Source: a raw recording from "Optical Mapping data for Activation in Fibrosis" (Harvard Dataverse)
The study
The collection holds optical activation maps of paced atria from 7 animals, 3 controls and 4 with a history of persistent atrial fibrillation, each paced from four sites.

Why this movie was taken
It is one recording of that set, not chosen for what it shows: control animal G19008, paced from the "top" electrode (aortic side; this may not be the top of the screen). The left atrial roof (epicardium) of an isolated, perfused goat heart is stained with the voltage dye di-4-ANEPPS; blebbistatin suppresses contraction. Left: raw fluorescence. Right: same field, -dF/F against the first 40 ms, brighter = depolarised, black -0.3% to white 3.4%, Gaussian-smoothed (1.4 ms is not involved; 1 camera pixel). Field 17 x 17 mm, 85 µm per movie pixel. 500 frames at 2 ms, from 1.634-2.634 s of a 10 s recording. Pacing is an S1 train every 500-600 ms, then one premature S2. Stimulus instants are not given; the authors' windows from movie start are 46-176 ms (last S1 beat) and 196-296 ms (S2 beat; listed coupling 130 ms, unverified). Dim areas are noisy; drift and motion are uncorrected.

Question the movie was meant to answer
When, where and in which direction does the tissue depolarise and recover around the S1 and S2 stimuli, if it responds to each?

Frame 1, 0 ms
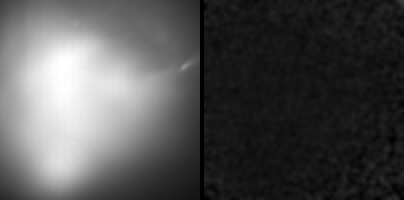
The left atrial roof of this goat heart is a thin sheet of atrial myocytes joined by gap junctions. A pacing stimulus lifts nearby cells to threshold, sodium channels open, and the current they pass into their neighbours carries the action potential across the sheet. Calcium current then sustains depolarisation while potassium currents gather to repolarise the cells, and sodium channels must recover before the tissue can fire again. Di-4-ANEPPS in the membranes loses fluorescence on depolarisation, hence the inverted signal; blebbistatin uncouples this electrical activity from contraction. The experiment asks how the sheet conducts a regular S1 beat and then an early S2, which tests whether excitability has returned, here in an atrium without a history of persistent fibrillation.

At present the myocytes appear to be at rest, in the diastolic interval before the last S1 beat: the voltage map is uniformly near zero, with no front or repolarising tail. The map is referenced to these same first 40 ms, so flatness alone cannot prove rest, but a passing wave would probably leave a gradient. Raw fluorescence mostly reports how much dye and light each region has; the dim margins, especially at the lower right, will give less reliable timing.

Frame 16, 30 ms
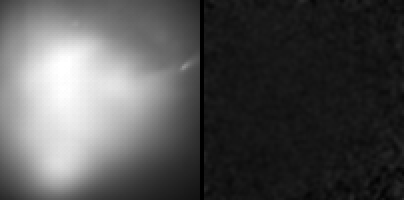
The atrial myocytes stay quiescent through these 30 ms: the voltage map remains flat across the roof, and the only variation is flicker in the dim margin, which changes from frame to frame without travelling and so is not conduction. This strengthens the earlier reading of diastole. A wave crossing the field, or a repolarising tail, would have changed the signal over this time even against a baseline taken from the same period, although a slow drift in potential would be hidden.

Underneath, the inward rectifier potassium current is probably clamping the cells near their resting potential. At that voltage, after the long S1 interval, most sodium channels should have recovered from inactivation, leaving the sheet fully excitable. No local depolarisation marks a capture site yet, so either the S1 stimulus has not been delivered or its wave has not reached this field.

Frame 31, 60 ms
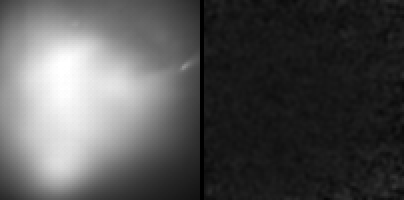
The atrial myocytes are still at rest: no part of the roof has depolarised by 60 ms, although the authors' S1 window opened at 46 ms. That window brackets the beat and does not mark the stimulus, so 14 ms of silence is no sign of failed capture. The frames after 40 ms lie outside the reference period, and the map stays near zero in them too, so potential has not shifted measurably from that baseline. This makes diastole more secure than the earlier frames could.

The dim lower-right margin looks slightly lighter in places from 50 ms, but the patches change shape and do not spread into the well-stained tissue, so I read them as noise, not an early front. In healthy atrium, conduction near 1 m/s would cross this field in roughly 20 ms, so once the S1 wave enters, most of the sheet should probably fire within a few tens of milliseconds.

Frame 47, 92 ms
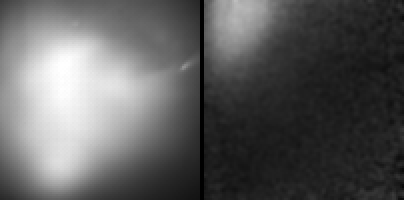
The S1 action potential has now entered the left atrial roof and is recruiting resting myocytes as it travels. The sheet is still silent at 82 ms, faintly depolarised at its upper-left border at 84-86 ms, and by 92 ms the cells there are roughly half to three quarters of the way up their optical upstroke, with the wave reaching about 5 mm inward while most of the roof still rests. Sodium current in the firing cells is probably flowing through gap junctions to bring those ahead to threshold.

In this corner the wave spreads at roughly 0.8-1 m/s, an ordinary speed for well-rested atrium, although a wave rising from deeper layers would appear to move faster than it does. The active zone reaches farther down the field than across it, which could reflect faster conduction along the fibres or simply the shape in which the wave arrived. Its soft edge probably mixes the upstroke with light scattered from neighbouring and deeper cells.

First activation at the border suggests a source outside the field, plausibly the "top" electrode, though a wave surfacing from deeper layers there is not excluded.

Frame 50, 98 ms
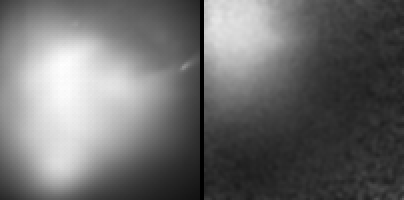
The S1 wave keeps invading resting atrium, while the cells it reached first are still climbing their optical upstroke. A single myocyte's sodium-driven upstroke takes only 1-2 ms, but here the signal needs about 11-12 ms to rise from 10 to 90%. Each site probably averages cells firing at slightly different times across the depth and width it samples: in rabbit ventricle with a longer-wavelength dye, optical upstrokes lasted 10-14 ms where microelectrodes gave 1-3 ms (PMC4400155).

Measured at half of each region's own amplitude, the front runs about 8 mm down the left side and 4 mm toward the right in 6 ms, apparent speeds near 1.4 and 0.7 m/s. Absolute brightness would make the downward wave look slower, because the tissue below gives a progressively smaller signal. The difference fits faster conduction along fibres running down the field, but front curvature or oblique arrival from deeper muscle could also produce it.

The left margin lagged at 92 ms and has since filled in, which favours entry through the upper border and sideways spread. The right roof remains largely unexcited, and no cells are yet visibly repolarising.

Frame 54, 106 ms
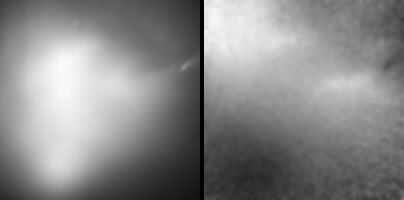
The S1 wave has now swept essentially the whole roof. Timed by steepest rise, cells along the left side fire in order from the upper border at 88 ms to about 99 ms some 14 mm below, and those on the right fire nearly in step at 101-106 ms. The apparent speed is about 0.7-1.3 m/s over the left and centre and near 1.8 m/s on the right, a complete crossing in under 20 ms, as expected of rested, well-coupled atrium.

The lower-left tissue looks unexcited, yet it makes a small rise, under a fifth of the upper-left signal, reaching half its height at about 100 ms, in step with its neighbours at 97-101 ms. A wave creeping late into that corner therefore does not explain its darkness. Background fluorescence from fat or other electrically silent tissue may dilute the voltage signal, or the corner may be silent and lit by light scattered from its neighbours.

From 102 ms, a band of cells along the tissue boundary on the right stands out, only about 2 ms ahead of the tissue beneath it. A fast muscle bundle along that boundary, or a deeper wave breaking through to the epicardium, could explain the near-synchronous activation. The field is too still for motion at the nearby bright edge to create a signal this size. No cells are visibly repolarising.

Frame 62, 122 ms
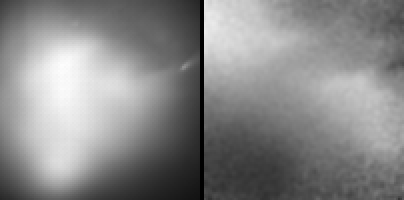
The S1 action potential has now reached every part of the roof that gives a clear signal, and the cells excited first begin to lose their peak depolarisation. On the right, the lobe below the boundary band rises most steeply at about 104 ms and is already at three quarters of its peak by 106 ms along several millimetres of its length; it completes its rise by 108-112 ms and then hardly extends. Such a tall strip rising almost together is faster than ordinary conduction along the surface would readily explain, which favours near-simultaneous arrival, perhaps from deeper muscle. In the human left atrial roof, the septopulmonary bundle overlies the septoatrial bundle (PMC11993803); a comparable layering in the goat could carry a wave beneath the surface.

The upper-left and central tissue fades gradually from about 106-112 ms, in the order it fired, consistent with early repolarisation as transient outward potassium current helps end the peak. Most of this tissue is still well depolarised.

The lower-left tissue stays dim, with no second, later front entering it. It keeps only the small rise it made in step with its neighbours, so slow delayed conduction is unlikely; a diluted signal, or local block seen through scattered light, both remain possible.

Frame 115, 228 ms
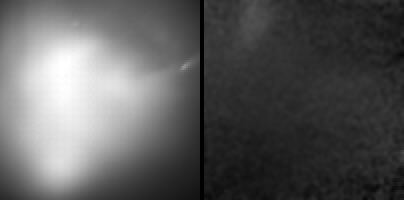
The S1 action potential ends as the myocytes repolarise, but a small group near the upper border depolarises again before that recovery is complete. Half-recovery comes at about 162 ms near the upper border and 174 ms in the right lobe, so recovery broadly follows the order of activation, and most regions stay depolarised for a similar 66-78 ms. Calcium current is probably waning while delayed and inward rectifier potassium currents restore resting potential. At 210 ms about a quarter of the peak signal remains, and still 15-20% at about 226 ms; slow drift could account for part of this.

The lower-left tissue never shows a late front; its weak signal fades with the rest. That keeps a diluted signal, or block with light scattered from neighbours, as the remaining explanations.

The new patch, roughly 2 mm wide and 4 mm long, was absent at 210 ms, becomes just visible at about 226 ms, and is probably the start of the S2 response. It appears about 140 ms after S1 first showed, compatible with the listed 130 ms coupling. It is faint and confined, so whether these incompletely recovered cells, with some sodium channels probably still inactivated, can excite the rest of the roof is still open.

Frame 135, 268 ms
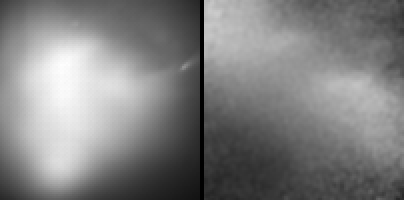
The premature S2 action potential now propagates through most of the roof, so the cells at the upper border had regained enough excitability about 140 ms after S1 to excite their neighbours. The patch lengthens downward by 234 ms, fills to the left margin by 242 ms, then creeps rightward at very roughly 0.15 m/s until 254 ms. The right lobe then rises over several millimetres by 262 ms and strengthens by 268 ms.

From first visible signal to this lobe takes about 30 ms, against roughly 20 ms for S1. Such slowing is expected when sodium channels are incompletely recovered and supply less current to the cells ahead.

S2 repeats S1's upper-border entry and nearly synchronous right side, which favours a fixed structure, such as a fast bundle or deeper muscle, over chance motion; surface data cannot separate these. The lower-left tissue again responds weakly, so dilution or block both remain possible. Repolarisation is not yet evident.

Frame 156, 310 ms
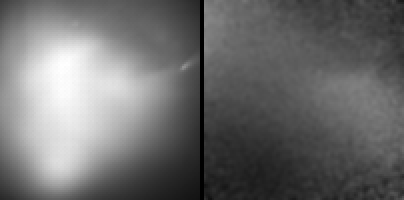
The S2 action potential is now repolarising across the roof, and no new front has followed it. The upper-left and central cells are already losing depolarisation by 276 ms, while the right lobe holds until about then and declines afterwards. Half-recovery comes at about 304 ms near the upper border, 312 ms at the left margin and 316 ms in the right lobe. That is the order in which these cells fired, but compressed: they fired over about 30 ms and recover within about 15 ms.

The compression arises because the action potentials on the right and in the centre are shorter than after S1, about 54-58 ms instead of 70, while those near the upper border barely change at 74 ms. Premature firing shortens atrial action potentials when calcium current has had little time to recover and potassium currents from the last beat have not fully switched off; why the right side shortens more is not shown. By 310 ms the signal has sunk to roughly half to two thirds of its 268 ms level, so recovery outlasts the authors' S2 window, which ended at 296 ms.

The lower-left tissue again shows no late front, which makes slow delayed conduction there less likely but cannot separate signal dilution from block. So far the premature beat shows no sign of re-entry within this field.

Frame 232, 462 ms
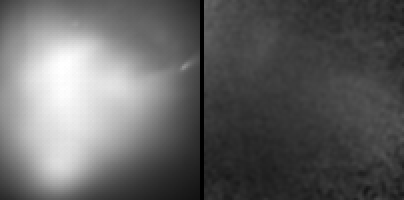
The atrial roof fires a third action potential, outside both of the authors' windows, so activity did not stop with S2. It starts before the cells have fully recovered: at about 345 ms a quarter to a third of the S2 peak signal remains. A strip reaching about 8-9 mm into the field from the upper border is first visible near 346 ms and fires almost together at 352-354 ms, about 123 ms after S2.

The strip's wave moves to the left margin at only about 0.26 m/s, against about 0.6 m/s for S2, and climbs that margin from below. Toward the right it meets a steep line of delay: cells just across that line fire only at about 392 ms. The lower central field fires in between, at about 376 ms, and the boundary band and right lobe at 386-392 ms, so the wave probably reached the right side from below, around tissue still refractory or conducting very slowly. This differs from S2, and the short rest probably left too few available sodium channels for direct spread.

An extra stimulus, re-entry partly outside the field and a rapidly firing focus all remain possible. By 462 ms most cells are well into repolarisation, but a faint patch about 4 mm inside the upper border may be a fourth activation beginning, roughly 115 ms after the third; its spread would have to confirm it.

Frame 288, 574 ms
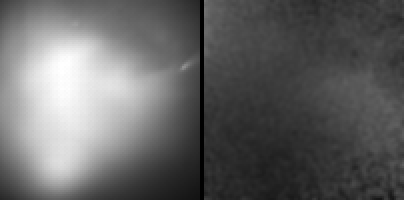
The atrial roof fires a fourth action potential, so the faint patch at 462 ms was real. It starts in cells about 4 mm inside the upper border, which fire at 466-472 ms; the border itself follows at 474 ms, and excitation spreads sideways at about 0.28 m/s, reaching the left margin at about 490 ms. The right side, still silent at 500 ms, fires almost together: the boundary band at about 512 ms and the lobe at 518-520 ms.

The upper border fires 120 ms after its third beat, close to the previous interval of 124 ms, so the rate is settling and not accelerating further. The right band follows the upper border by about 38 ms, the same as in the third beat, against 28 ms for S2 and 14 ms for S1. Sodium channels caught before full recovery would probably slow conduction this way, although a changed path through deeper muscle is possible.

The wave starting within the roof instead of at its border argues against simple repeated entry from the "top" electrode. Rapid activity sustained by a re-entrant circuit, a focus or a wave surfacing from deeper muscle all remain possible. By 574 ms most cells are well repolarised, the late-firing lobe is recovering last, and no fifth front is yet clear.

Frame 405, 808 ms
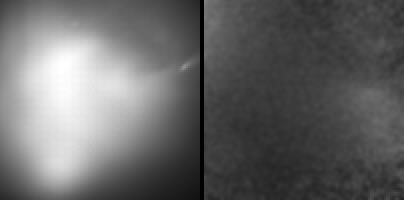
Rapid activity persists in the roof, and for about one turn its waves circle the middle of the field. A fifth wave starts about 3 mm inside the upper border by 578 ms and creeps to the left margin at about 0.18 m/s, arriving near 610 ms. The lower central tissue follows faintly at about 604 ms, and the right lobe fires at 640-648 ms, starting at its outer edge. The boundary band next to it fires only at 674 ms, and upper-left cells fire again between 688 and 714 ms, giving the sixth wave. That one spreads left at about 0.14 m/s, reaching the margin by 736-742 ms as cells behind it repolarise, and the lobe fires again at about 770 ms. By 808 ms the upper left is almost recovered while the lobe remains partly depolarised.

Upper left, lower field, right lobe, band and upper left again, in about 110 ms, is the order a re-entrant wave would produce, each region having just time to recover before the front returns. The lower limb is weak and only one full turn is clear, so breakthroughs from deeper muscle firing in sequence could mimic it. Slow fronts with recovery close behind fit sodium channels firing before full recovery and shortened action potentials. Repeated stimulation from one electrode is now less likely; re-entry or early fibrillation is favoured, though a shifting focus remains possible.

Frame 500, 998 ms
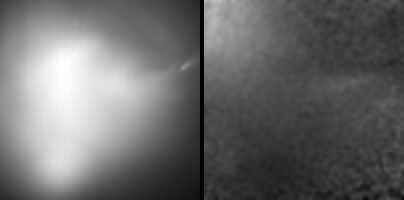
The roof is still firing rapidly when the recording ends, and two more waves have crossed it. The first does not restore the S1/S2 order. A wide strip through the centre and the boundary band fire nearly together at 814-820 ms, followed by a patch about 3 mm inside the upper border. The front then moves left at only about 0.13 m/s, reaching the margin at about 860 ms, and the right lobe fires late, at 882-888 ms.

By 930 ms most cells have recovered as far as they now do between beats, still above their resting signal. A strip through the centre and upper left then fires almost together at 940-944 ms, and its front moves left at about 0.12 m/s, reaching the margin at about 980 ms as cells behind it recover. The band fires at about 950 ms, but the lobe below rises only faintly. Its cells fired about 65 ms earlier and may still be refractory, so local block is plausible, though the movie ends too soon to exclude delay.

Large areas firing at once, then slow sideways spread, could be waves surfacing from deeper muscle into partly refractory surface tissue. The variable routes fit re-entry or early fibrillation; a focus or continued stimulation remains possible. Both S1 and S2 evidently propagated, and repetitive activity followed S2 even in this control atrium, but what maintains it is not established.

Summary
The left atrial roof conducts as a sheet of coupled myocytes: sodium current in firing cells excites their neighbours, then potassium currents restore rest before the next beat. The cells rested until about 84 ms. S1 entered at the upper-left border, crossed the field in under 20 ms and was about three quarters recovered by 210 ms. S2 entered the upper border at about 226 ms, before recovery was complete, reached the right side at about 258 ms and was repolarising by 276-310 ms.

Activity did not stop there. The left margin fires eight times, at about 92, 237, 366, 486, 608, 736, 858 and 978 ms, so cycles after S2 settle at 120-130 ms. Spread toward that margin slows from about 0.6 m/s in S2 to 0.26-0.28 m/s in the third and fourth beats and 0.12-0.14 m/s in the last three, as expected if sodium channels recover incompletely. From the fourth beat the waves start inside the roof instead of at its border. Between about 580 and 700 ms activity turns once around the middle of the field. Re-entry is favoured, but a focus, breakthrough from deeper muscle or continued stimulation is not excluded.

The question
Largely answered. The tissue responded to both beats. S1 fires the upper border at 88 ms, the left margin at 92 ms, the centre at about 102 ms and the right side at 101-106 ms, travelling downward and rightward. S2 fires the upper border at 230 ms, the left margin at 236-240 ms, the centre at 256 ms and the right lobe at 258-260 ms. Half-recovery follows the same order: 162 ms (upper border) to 174 ms (right lobe) after S1, and 304 to 316 ms after S2, when the right-side action potentials were shorter (about 58 instead of 70 ms). The lower-left tissue gives a small S1 rise in step with its neighbours at about 100 ms, so it was not simply late; dilution of its signal, or block seen through scattered light, remain possible. Stimulus-to-response delay, full recovery times and true conduction speed in the wall's depth remain unresolved.

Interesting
1. Rapid activity follows S2 in a control atrium. In one other control of the set, extra beats followed S2 but stopped by about 0.6 s, and in another S2 gave a single response. Here the sequence upper left, lower field, right lobe, boundary band and upper left again suggests a re-entrant turn. From the third beat the left margin also fires from its inner end upward, by about 6-16 ms over 5 mm. I am confident of the repetition and reversal, moderately of the turn, because its lower limb is weak. Stimulus records, longer recordings and wider or two-sided mapping would test the source.

2. The right side activates too synchronously for slow surface spread in S1 and S2, perhaps through a fast bundle or deeper muscle. Later the band and lobe separate, the band firing about 28 ms after the lobe near 674 ms and about 65 ms before it near 820 ms, so they are probably distinct pathways. The tissue moved far too little to create the band's signal. Simultaneous endocardial mapping and histology would test this.

3. Signals shrink over the first three beats, then hold in the upper left but keep falling in the centre and right lobe until about the fifth, above a raised diastolic level. Two other control recordings drift only about 0.1-0.2% over the second, against 0.6-1.1% here, so incomplete repolarisation probably contributes, though drift particular to this heart is not excluded. Microelectrodes, or ratiometric imaging with a bleaching control, would separate these.

